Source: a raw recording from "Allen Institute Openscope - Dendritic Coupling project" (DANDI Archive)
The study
The authors image two depths of visual cortex at once with a dual-beam two-photon mesoscope in awake, head-fixed mice on a wheel, to ask whether coupling between apical dendrites and cell bodies depends on how well visual input matches predictions. Mice are habituated to visual sequences that are violated in later sessions.

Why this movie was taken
It is one of many recordings, not chosen for what it shows, here with natural movies in their habitual forward direction. Female mouse 698808, 107 days old (Rbp4-Cre;Camk2a-tTA;Ai93), V1; GCaMP6f in layer 5 pyramidal neurons, brighter when calcium rises. Left: nominal 12 µm, aimed at apical dendrites. Right: nominal 350 µm, aimed at cell bodies. Contrast is fixed but set separately per panel; bright cells can ghost in the other panel. Motion-corrected and denoised by the authors; 3 raw frames (9.5 Hz) averaged, about 0.3 s per frame, 0 to 50.11 s. Scale not recorded. 'Touch of Evil' 0.7-9.7 and 10.7-19.7 s; 'worms' 20.7-29.7, 30.7-39.7 and 40.7-49.7 s; blank between. Recorded running (2.5 s means): about 7.5-25 s (19-30 cm/s), 27.5-32.5 s (12-22) and 40-45 s (7-13); otherwise 0-3.

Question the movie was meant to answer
Does calcium signal change in either plane, where, and when relative to the movies, blanks and running?

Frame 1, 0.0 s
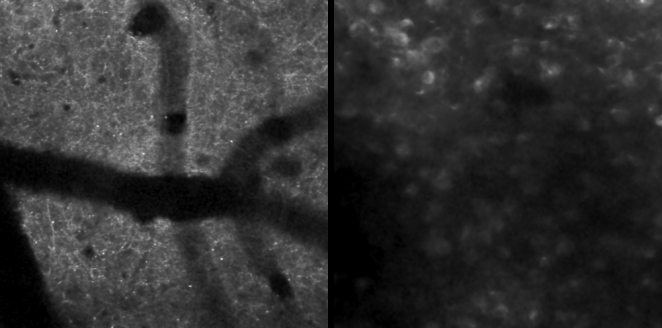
Layer 5 pyramidal neurons span most of the cortical depth. The cell body fires the output spikes, and a thick apical dendrite climbs to layer 1, where its tuft receives largely feedback and modulatory input. In other work, back-propagating spikes carry somatic activity up to the tuft, while dendritic calcium spikes can drive bursts at the soma, so calcium in the two compartments may rise together or separately. GCaMP6f reports those rises here while the mouse sees familiar clips and alternately runs and rests, so visual drive and the arousal of running could both move the signal.

At this moment the screen is blank and the animal is nearly still. In the superficial plane, fine processes and bright puncta form a dense mesh, consistent with tuft branches, interrupted by unlabelled surface vessels whose blood excludes the indicator. In the deep plane, a few cell bodies stand out near one edge, several as rings because GCaMP is largely kept out of the nucleus; much of the rest is dim, probably through blood-vessel shadowing, sparse labelling or low resting calcium. One frame cannot separate high expression from activity, so these bright cells are a baseline, not evidence of firing.

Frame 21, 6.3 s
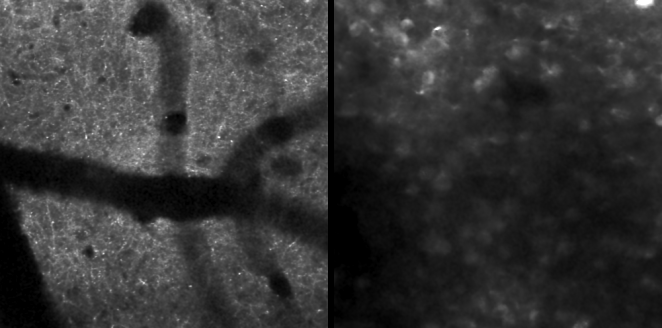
Individual layer 5 neurons are firing in brief, scattered bouts while the first clip plays and the mouse is still nearly motionless, so running is unlikely to be the cause. In the deep plane, different cell bodies take turns. Two dim ones rise faintly near 1 and 2 s, then two somata of the bright edge group flare together at 2.5-2.8 s. One is dim again by 3.5 s, while the other decays through 4.1 s, when a cell at the field edge flares; another edge cell is bright by 6.0-6.3 s. This fast rise and slower fall fits short spike bursts reported by GCaMP6f. At 5.0-5.7 s a small process beside a ring-shaped cell lights while that ring barely changes, so it may belong to another neuron.

In the superficial plane, short strings of puncta light from about 3 s in shifting places. They look like single branches, but in sparsely labelled V1 layer 5 neurons only about 3% of tuft events are confined to one branch (PMC6974354), so each may be the visible part of a larger tuft event. The mesh around them brightens only slightly, by about 5% up to 4 s and again near 6 s, so there is no strong plane-wide rise. Matching branches to somata is not possible here, and with only 0.7 s of blank beforehand, clip-driven and spontaneous activity cannot be separated. Many cells bright at the start stay steady, consistent with baseline expression, but the edge-group flares show that some of that brightness varies with activity.

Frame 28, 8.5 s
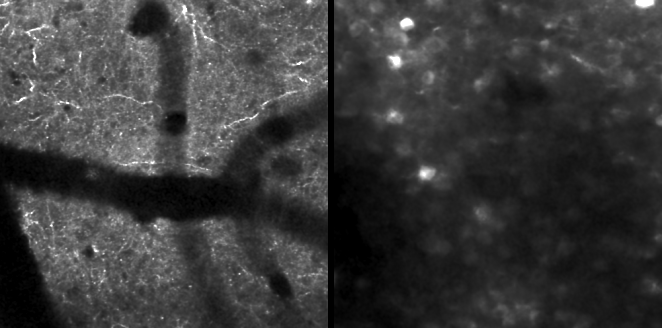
Layer 5 has shifted from isolated bouts to strong calcium rises in several neurons and across connected tuft branches. In the superficial plane, one long branch is faintly visible at 7.6 s. By 7.9 s it and nearby radiating branches are bright, probably one neuron's tuft engaged as a unit, by back-propagating bursts or a dendritic calcium spike. It fades by 8.5 s as other branches light elsewhere. This adds large tuft events to the single-branch activity noted earlier. The mesh between them brightens too, by about a tenth, so thinner or out-of-focus processes probably take part.

Three cell bodies also brighten at 7.9 s and two more clearly by 8.5 s, so both compartments become active within the same few frames. At 0.3 s per frame, their order is unresolved, and these cells need not own these branches; a faint patch inside the surface vessel rises and falls with a bright soma at the same spot, so it is a ghost.

The timing fits the start of running, known only to about 2.5 s, but the clip is still playing, so arousal, visual content or both could be driving it.

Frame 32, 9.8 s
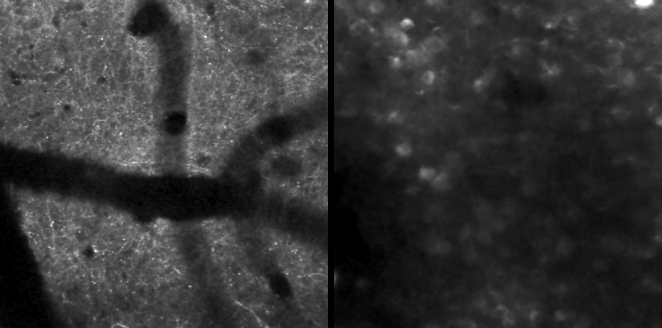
The burst of layer 5 activity is subsiding in both compartments, with calcium being cleared faster than new spikes replenish it. Most tuft branches lit at 8.5 s are gone by 9.1 s, and the brightest somata dim progressively to 9.8 s.

The decline is staggered, so neurons are not switching off together. A branch beside the surface vessel strengthens at 8.8 s, linking segments that had looked separate into one forked process, then is nearly gone by 9.5 s. One dim soma brightens at 8.8 s, stays up at 9.1 s and then fades, while a fine branch near the far edge of the superficial plane appears around 9.1 s. The branch and soma rise in the same frame, but nothing shows they belong to one cell.

The decay begins before the clip ends at 9.7 s, so clip offset cannot have started it. Running continues, so locomotion alone does not hold these cells at high calcium; a transient response to running onset or to particular scenes both remain possible.

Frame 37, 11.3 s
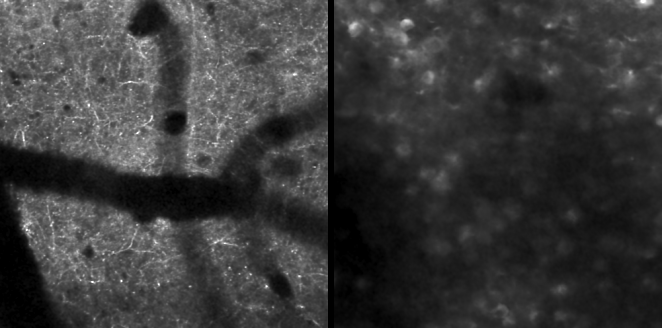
Apical tufts across the superficial plane have just been recruited almost together after a quiet stretch. In the blank, a small group of somata and one near the field edge brighten at 10.1 s, then fade by 10.7 s; a short pair of tuft segments lights at 10.4 s and is weaker by 11.0 s. So some layer 5 neurons stay active without a clip, even during running.

At 11.3 s, many separated branches on both sides of the large vessel brighten within one frame. Several were already faintly visible in place and the vessels have not moved, so calcium entry explains this better than a focus shift. Their spread suggests several neurons sharing a drive. The deep response is more modest: one soma clearly brightens, with weaker rises elsewhere, though the parent somata may lie outside this plane.

The clip restarted at 10.7 s while running was already under way, favouring visual input over running onset. The notes record no such surge after the first clip's start at rest, so running may be amplifying the response; chance remains possible.

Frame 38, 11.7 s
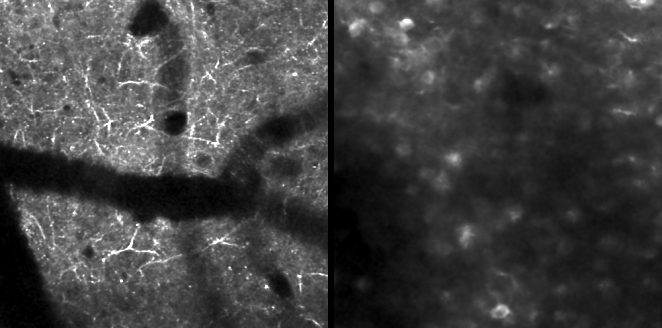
The tuft recruitment that began at 11.3 s is now much stronger, about 1 s after the clip restarted, and is the largest so far: roughly 14% of the vessel-free tuft plane is lit, against about 4% in the 8.8 s bout. Branches that were faint have brightened along their length, including both arms of a fork beside the large vessel, and new branches have joined around the smaller vessel. Filling of whole forks suggests regenerative spikes spreading through each tuft, from back-propagating bursts or dendritic calcium spikes, rather than isolated synaptic inputs. The continued climb suggests repeated spiking or staggered onsets. The mesh between branches brightens as well, by about a fifth since 11.0 s, while the vessels stay dark, so many processes too fine or too far out of focus to resolve probably share the drive.

The somata now take part more clearly, strengthening the earlier modest deep response. One ring-shaped cell lights sharply, and at least two others and an already bright cell rise, while several neighbours stay flat or dim, so this is a selective group. Short processes light near one edge of the deep plane too, possibly local dendrites or ghosts of tuft branches. Somata may be lagging tufts slightly, but unmatched cells and 0.3 s frames cannot establish that. Visual drive and running remain inseparable.

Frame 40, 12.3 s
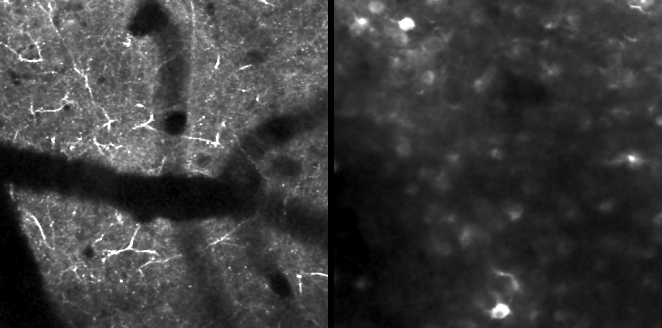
Layer 5 activity is now passing from one set of neurons to another instead of growing everywhere. In the superficial plane, the radiating cluster and a crossing branch beside the smaller vessel lose calcium by 12.3 s. Meanwhile a long branch fills further along its length, and separate branches near the field edge brighten. Several forks beside the vessels stay bright throughout; GCaMP6f usually decays within a fraction of a second, so their neurons are probably still bursting.

The deep plane is just as selective. The ring-shaped soma that lit at 11.7 s climbs until its dark centre is lost, probably through display saturation and out-of-focus cytoplasm, and a nearby curved process brightens with it, perhaps its own dendrite. Another small soma with lateral processes lights at 12.0 s and strengthens, and one in the bright edge group rises, while two mid-field somata fade.

The clip and running both continue, so this turnover suggests neuron-specific drive, perhaps changing scene content, on top of any shared arousal.

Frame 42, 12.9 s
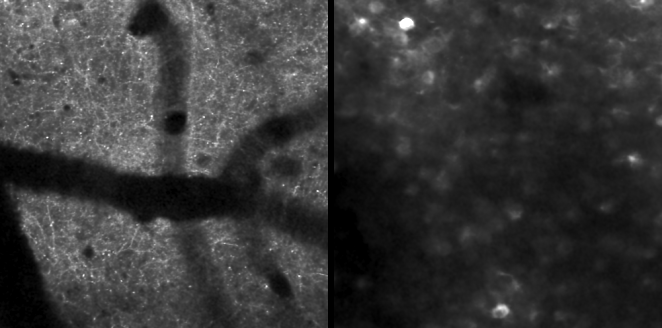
Tuft activity has ended across the superficial plane, probably because bursting stopped in many neurons within a fraction of a second. Forks beside both vessels are much dimmer by 12.6 s, while a segment beside the smaller vessel and a field-edge branch stay bright for one more frame; by 12.9 s, nearly all have faded into the mesh. Faint fork outlines remain in place and the vessels have not moved, so calcium clearance explains this better than a focus shift. The handover described at 12.3 s was therefore brief, since the newly recruited branches faded too.

Somata decline less completely. The strongly active ring-shaped cell shows its dark centre again but remains bright, while the soma with lateral processes and the nearby curved process dim. Thin dendrites usually clear calcium faster, though continued somatic firing is possible. One edge-group soma, bright since 11.7 s, does not decline at all, so it is probably still bursting while the tufts in view are almost silent.

The clip and running continue, so neither sustains the tuft response by its mere presence; changing scene content or adaptation could have ended it.

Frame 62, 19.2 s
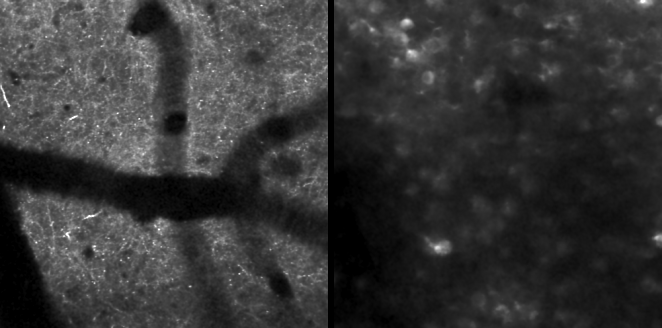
Layer 5 activity restarts after a lull while clip and running continue, so the quiet at 12.9 s was a pause, not lasting adaptation. By 13.9 s the strongly active ring-shaped soma is dim, showing its calcium also clears. A field-edge soma flares at 15.1-15.4 s, and a few others rise weakly at 15.1 and 16.1 s. By 17.0 s separate tuft branches on both sides of the large vessel are bright, including a long one faintly visible at 15.1 s. These fade by 18.3 s as another long branch fills, and different short segments are lit at 19.2 s, consistent with successive dendritic events in different neurons.

The deep plane shows only a few somata lighting at each moment. One, faint at 18.3 s, is bright at 19.2 s together with a short process, probably its own dendrite.

One edge-group soma has stayed bright from 11.7 to about 18.6 s, waxing and waning before it dims by 19.2 s. A plateau of about 7 s far outlasts a single GCaMP6f transient, so this cell probably fired repeatedly, including from 13 to 15 s when the tufts in view were almost silent. With running still under way, changing scenes or internal fluctuations could set this timing.

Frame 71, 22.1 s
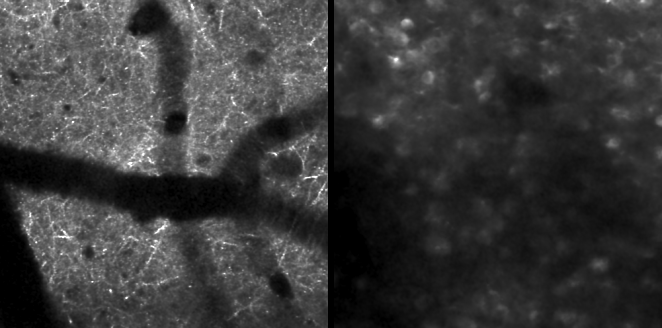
Apical tufts across the superficial plane have been recruited together again, this time after the switch to the worms clip at 20.7 s. They were nearly silent from 20.2 to 21.1 s apart from a few puncta. One field-edge branch and short segments lit at 21.4 s, and by 22.1 s long branches and forks were bright on both sides of the large vessel, with unmoved vessels again favouring calcium entry over a focus shift.

The recruitment comes about 0.7-1.4 s into the clip, resembling the 11.3 s surge and making a chance coincidence less likely. Clip onset or early scenes may therefore engage tufts, perhaps more readily during running, which continues throughout.

The deep plane follows a partly different course. Several mid-field somata rise from 19.5 s and peak near 19.9 s, around the end of the last clip at 19.7 s, together with a few short tuft branches. Those branches are gone by 20.2 s, when the somata are fading more slowly and another briefly lights. All are dim by 20.8 s, and at 22.1 s only a few other somata brighten despite the broad tuft surge. The tufts can thus rise with little deep counterpart, though their parent somata may lie outside the deep view.

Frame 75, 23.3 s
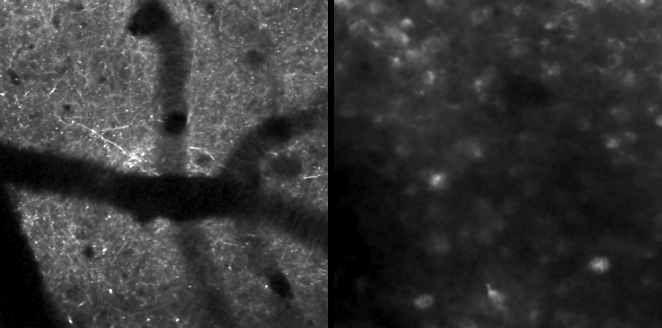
The broad tuft response is ending while a few deep somata become strongly active, so the two planes diverge again. Tuft branches across the superficial plane are still widely lit at 22.4 s, but many fade by 22.7 s and most by 23.3 s. One long branch beside the large vessel does the opposite: it brightens at 22.7 s and persists, with a short neighbouring segment joining at 23.3 s, so dendritic events continue in individual neurons.

Four somata rise in turn: one brightens at 22.4 s, one with a tapering process (probably its dendrite) by 22.7 s, a mid-field cell by 23.0 s and another near the field edge by 23.3 s. Staggered onsets suggest separate firing bouts rather than merely slow somatic clearance. The mid-field soma and the long branch share a similar time course, but nothing shows they are one cell.

The surge again fades within about 1-2 s while clip and running continue, as after 11.3 s, favouring a transient response to clip onset or early scenes.

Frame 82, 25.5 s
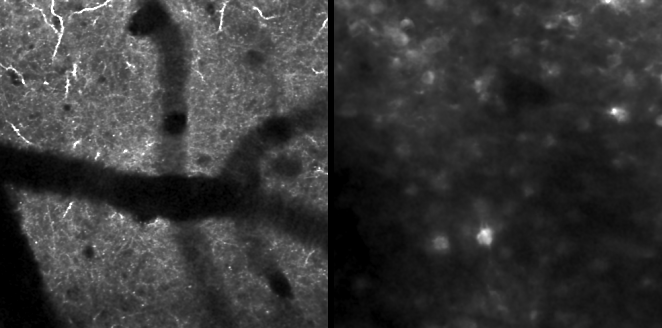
Apical tufts are recruited together again, this time in the middle of the clip. The last events of the previous bout clear first: the long branch fades by 23.6 s and its neighbouring segment by 24.0 s, while another mid-field soma rises and falls over the same frames. A thin branch lights faintly across the large vessel at 24.6 s and weakens by 24.9 s. At 25.2 s, thick forked branches brighten within one frame and strengthen by 25.5 s, most of them on one side of the large vessel. Filling along whole forks again suggests regenerative tuft events, perhaps in only a few neurons.

One soma is barely visible at 24.9 s, bright at 25.2 s and brighter at 25.5 s, tracking the tufts, while another beside a process flares only at 25.5 s. Its neighbour, active since 24.0 s, stays steady.

This surge comes about 4.5 s into the clip, so clip onset cannot be the only trigger, as the 23.3 s note leaned towards. Particular scenes, internal fluctuations or the end of running near 25 s remain possible.

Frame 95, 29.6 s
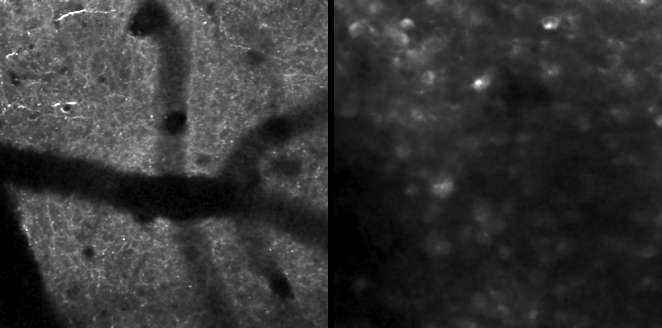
Layer 5 activity moves to new neurons, falls quiet, then partly returns, all within the worms clip. The thick forks lit at 25.5 s dim by 26.2 s, and their brightest soma fades more slowly, to near background by 27.7 s. At 26.5-26.8 s other tuft branches light, including a long one beyond the large vessel, covering nearly as much of the plane as the forks did (about 4%) but with little overlap, so this is a second broad recruitment by largely different neurons. One edge-group soma flares from 26.2 s, a second joins from 26.5 s, and several mid-field somata rise. Both compartments are therefore active together again, though still unmatched to one another.

Running is recorded as nearly absent from about 25 to 27.5 s, so this joint activity probably does not need ongoing locomotion. Tufts are then almost silent at 27.7 and 28.4 s, around when running resumes, which argues against an immediate tuft-wide surge at running onset. By 29.0 s a few fine branches and somata light; one edge-group cell and the soma beside the dark patch flare a second time, showing repeated bouts. A different mid-field soma and a long branch are brighter at 29.6 s.

A thin process visible over several frames could reflect a slight focus change, but not these selective flares.

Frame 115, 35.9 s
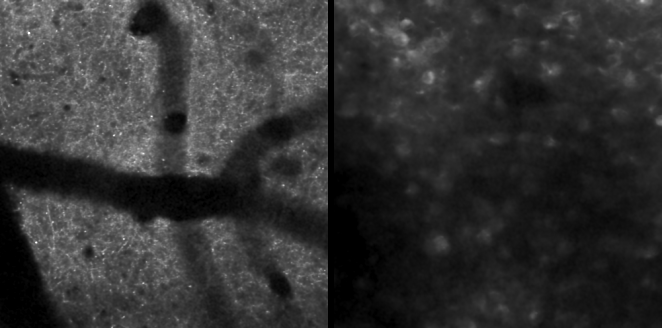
Apical tufts are recruited again after the clip restart at 30.7 s, but weakly and briefly, before layer 5 activity falls back to a few neurons at a time. Branches bright at 29.6 s have cleared by 30.3 s. At 31.2 and 31.5 s, 0.5-0.8 s into the clip, about a dozen separate branches light on both sides of the large vessel and the mesh brightens by about a tenth; nearly all are gone by 31.8 s. About 1.6% of the plane lights, against 5% after the first worms start, and the deep plane barely responds. Some 40% of what lights here also lit at 22.1 s, including short segments across the large vessel and a field-edge branch, so part of the response probably belongs to this clip's opening. Adaptation to the repeat, or a different internal state, might explain why it is smaller, since running is again recorded.

Somata continue to fire in separate bouts. One at the field edge peaks at 30.3 s in the blank, dims, then flares again at 33.4 s, while an elongated soma peaks near 32.5 s and fades. Two others are lit by 35.0 s, with a few fine tuft branches; by 35.9 s the tufts are nearly silent. No thick forks appear between 35.0 and 35.9 s, around the scenes matching the 25.5 s surge, so those scenes do not reliably evoke it.

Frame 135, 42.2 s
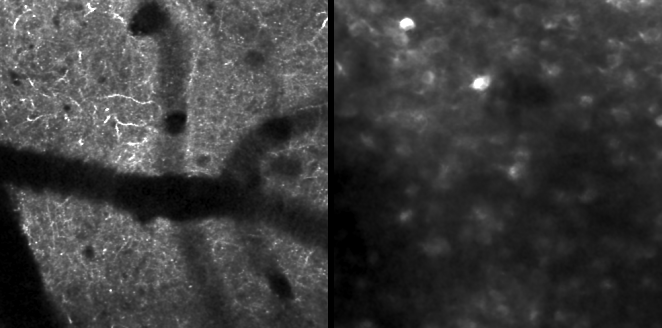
Apical tufts are recruited together again after several seconds at rest in which only deep somata were conspicuously active. One edge-group soma flares at 36.6-36.9 s; another and a field-edge cell are bright by 37.8-38.1 s, and all are near baseline by 40.0 s. The tufts stay almost silent throughout, so these neurons can burst without visible tuft calcium, although their own tufts may lie out of view.

At 41.3 s a field-edge branch and short segments beyond the large vessel light while the somata stay dim. These include the same segments that lit 0.5-1.4 s after the two earlier worms starts, which suggests tufts responding to this clip's opening. By 42.2 s those segments have faded, but many long, forked branches are bright, mostly on one side of both vessels. The edge-group cell flares again, the soma beside the dark patch lights strongly, and a mid-field soma rises modestly.

This surge falls within 1.5 s of the clip restart, with slower running (7-13 cm/s) than at 30.7 s, yet it is larger, so neither running speed nor steady adaptation to the repeated clip sets its size. Clip onset and renewed running nearly coincide, so their effects on the forks cannot be separated.

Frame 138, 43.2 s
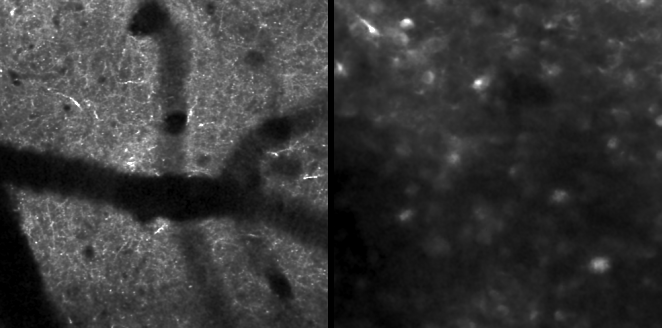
Layer 5 activity passes to a new set of neurons as the tuft surge ends, with both compartments turning over together. Most forks lit at 42.2 s hold through 42.5 s, then drop sharply by 42.9 s; the cluster beside the large vessel clears a frame later. Meanwhile, short branches near the side vessel and across the large vessel strengthen by 42.9 s and persist, and a separate long branch brightens only at 43.2 s. These look like dendritic events in a few individual neurons rather than a second broad recruitment.

In the deep plane, the edge-group cell, the soma beside the dark patch and a mid-field soma dim over staggered frames. A field-edge cell flares from 42.5 s, a soma far from this group by 42.9 s, and two mid-field somata by 43.2 s, when a tapered process, probably a dendrite, also lights strongly.

The clip continues and running is recorded throughout, so the surge again ends without either stopping. That fits changing scene drive, adaptation or internal fluctuation.

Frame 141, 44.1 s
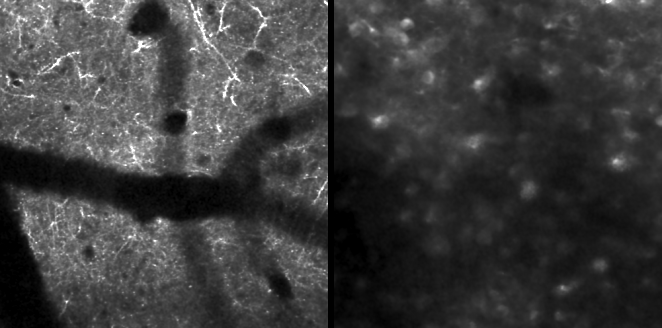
Layer 5 tufts are broadly recruited a second time within about 2 s, after a short lull in both compartments. The segments and tapered process active at 43.2 s dim by 43.5 s, and the brightest soma fades more slowly. At 43.8 s new branches are faintly visible in place. By 44.1 s they are bright along long, forked stretches, mostly on one side of the large vessel, with fainter branches beyond it. This steep rise again fits regenerative tuft events, probably in several neurons sharing a drive.

One small soma with a short process lights at 43.8 s, and four scattered somata brighten clearly only at 44.1 s. The faint early branches do not establish that tufts lead, since the cells are unmatched.

The surge comes about 3.4 s into the clip, during continued slow running. At the matching point of the first worms showing, near 24 s, no broad surge was seen, so one fixed scene is an unlikely sole trigger. Internal fluctuations in excitability, on top of visual drive, remain plausible.

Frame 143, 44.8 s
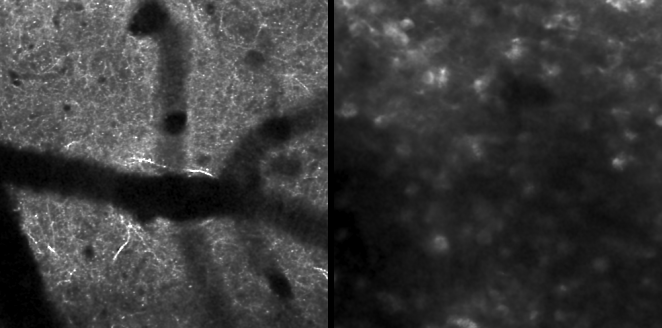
Layer 5 activity moves to a different set of neurons in both compartments as the second tuft surge ends within about 0.7 s. The long forks are weaker at 44.4 s and almost all gone by 44.8 s, while the vessels stay in place. Two roughly aligned segments along the large vessel's margin do the opposite: one is already faint at 44.1 s, both are bright at 44.4 s, and they persist. Their shared timing suggests one branch whose middle is hidden by the side vessel, though two neurons are possible. Across the large vessel, a fork strengthens by 44.8 s.

The scattered somata active at 44.1 s dim, one far-side cell more slowly. By 44.8 s, a close pair of somata, another beyond them and a distant ring-shaped cell brighten, along with part of the edge group, so somatic firing continues as most tufts clear. This repeats the 43.2 s turnover with the clip and slow running continuing, favouring brief, staggered bouts over one sustained shared drive.

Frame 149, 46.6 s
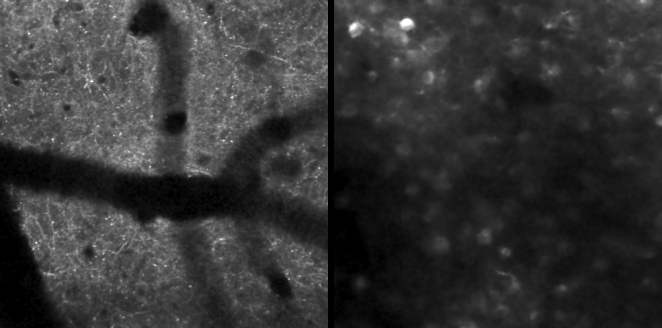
Layer 5 tufts stay in small, staggered events while somatic firing moves between cells and ends in a strong flare. The two segments along the large vessel's margin dim together by 45.1 s, supporting the single-branch reading; the fork across the vessel outlasts them and clears by 45.7 s. Short branches elsewhere light at 46.0-46.3 s and are weaker by 46.6 s, with no broad recruitment.

In the deep plane, a soma near the distant ring-shaped cell peaks around 45.7 s, then a small soma and a curved process, perhaps a dendrite, light at 46.0-46.3 s. By 46.6 s two edge-group somata are very bright within one frame, suggesting intense bursts with little tuft activity in view.

This is 5.9 s into the clip. The brighter cell is the same soma that began to flare at 26.2 and 36.6 s, so its bouts start 5.5-5.9 s into all three worms showings; its neighbour started at 5.8, 7.1 and now 5.9 s. A scene-locked response is therefore plausible. It is not exclusive, because the brighter cell also flared at 42.2 s and several times during the other clip.

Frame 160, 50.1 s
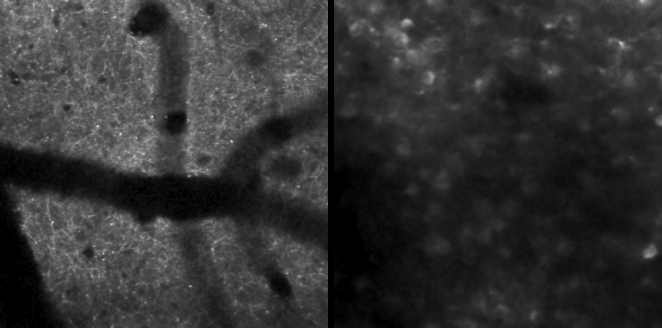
Layer 5 settles into sparse firing at rest as the last clip ends, with the tufts falling nearly silent while single neurons continue. The two edge-group somata stay bright at 47.3 s, then part: one is dim by 47.9 s, while the other fades only by about 48.8 s. That slow decline suggests prolonged bursting or a large calcium load in the second cell. A few separate tuft branches light at 47.3 s and are gone by 47.9 s, with no broad recruitment afterwards.

In the deep plane, a branched process flares at 49.5 s without a bright counterpart among the tufts, so it is probably a local dendrite, not a ghost. It precedes clip offset at 49.7 s and is fading by 50.1 s, when a field-edge soma lights in the blank; one cell cannot establish an offset response.

Across the recording, both planes change, sometimes together and sometimes not. Broad tuft surges came only during clips and mostly with running. A tuft rise followed every clip start except the first, at rest, though its size varied severalfold, other surges came mid-clip, and all ended while the clip went on.

